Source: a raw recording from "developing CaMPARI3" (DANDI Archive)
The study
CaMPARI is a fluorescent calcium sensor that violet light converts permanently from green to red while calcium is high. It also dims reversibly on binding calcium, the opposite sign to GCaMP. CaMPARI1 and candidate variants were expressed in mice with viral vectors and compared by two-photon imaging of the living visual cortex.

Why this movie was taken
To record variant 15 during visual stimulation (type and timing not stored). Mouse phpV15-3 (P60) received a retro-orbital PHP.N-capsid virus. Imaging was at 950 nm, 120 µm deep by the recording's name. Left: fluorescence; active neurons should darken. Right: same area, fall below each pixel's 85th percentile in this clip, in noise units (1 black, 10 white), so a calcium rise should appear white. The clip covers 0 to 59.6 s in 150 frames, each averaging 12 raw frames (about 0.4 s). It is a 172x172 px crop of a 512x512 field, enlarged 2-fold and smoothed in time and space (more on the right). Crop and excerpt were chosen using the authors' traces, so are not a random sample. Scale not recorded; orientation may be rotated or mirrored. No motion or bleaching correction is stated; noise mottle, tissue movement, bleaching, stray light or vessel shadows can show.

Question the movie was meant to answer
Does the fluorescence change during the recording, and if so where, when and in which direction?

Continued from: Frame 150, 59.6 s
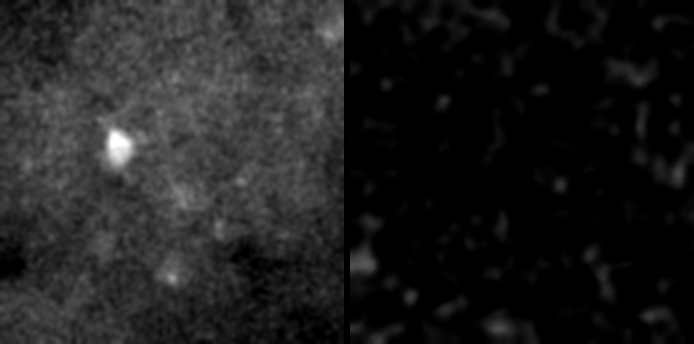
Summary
Neurons in mouse visual cortex express CaMPARI variant 15. Spikes open voltage-gated calcium channels, calcium binds the sensor and dims it, and clearance by pumps and exchangers restores brightness. Most cells stayed near their bright, low-calcium level for most of the minute, and no bleaching trend was visible.

One faint neuron below the bright one probably had two calcium transients. Its dip began near 7.2 s, reached about 9% at 8.8 to 9.2 s, was half recovered by about 11 s and almost gone by 13.6 s. It dimmed by about 13% at 33.2 s and recovered by about 36 s. A lower faint soma dimmed by about 8% near 18.8 s and 11% near 33.6 s, and more weakly at other times. A far-edge site lost about 10% near 18.8 s and again at 23.6 s. The bright neuron's soma dimmed modestly, by 3 to 5%, near 8.8, 34.8 and 49.6 s. A pale body cut off by the corner started dim and brightened over the first 23 s. Weak neuropil dips of 1 to 2% recurred (near 18, 23, 40 and 55 s); calcium, excitation or depth could each contribute.

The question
Partly answered. Fluorescence does change: the clearest local events are reversible dimming, the direction expected when calcium binds CaMPARI. The best evidence is the faint neuron's compact, soma-sized dips at 8.8 and 33.2 s, each followed by recovery. Their size is close to the roughly 10% typical of CaMPARI1 neurons responding to gratings in mouse visual cortex [PMC9871923]. The neuropil fell only about 1% at those times and a pale patch nearby barely changed, so field-wide dimming is not the cause. The lower soma and far-edge site are weaker evidence. Quiet frames at 27.2 and 59.6 s show the faint and lower somata with little or no dip.

The map shows only falls, but the fluorescence panel also shows slow brightening, most clearly in the corner body. Sideways drift was well under one original pixel; a depth change could still mimic dimming in such faint cells. Stimulus times are missing, so neither calcium nor a visual response is proven.

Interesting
First, the faint neuron's two transients, about 24 s apart, differed in shape. The first took about 2 s to recover halfway, with a stall; the second took just over 1 s. This could mean a longer burst or extra spikes the first time. I am moderately sure of the transients and unsure of their cause. Logged stimuli, depth-corrected traces and simultaneous electrical recording would test it.

Second, the bright soma dimmed slightly around both of the faint cell's transients, in step near 9 s and over a second late near 34 s. Weak shared input, with abundant sensor buffering calcium in the bright cell, could explain this, but so could small depth changes, since this soma also dimmed near 49.6 s without a clear transient elsewhere. Confidence is low. A co-expressed calcium-insensitive fluorophore would separate the two.

Third, the far-edge site dimmed twice to about the same depth, first with the lower soma and then largely alone, each time within a small neuropil dip. Neuropil calcium in this cortex is coherent over at least 200 µm [PMC5519560], so shared input with local differences is plausible. Confidence is low, because a field-wide brightness or depth change overlapped. Repeated trials with volumetric imaging and a structural marker would test it.

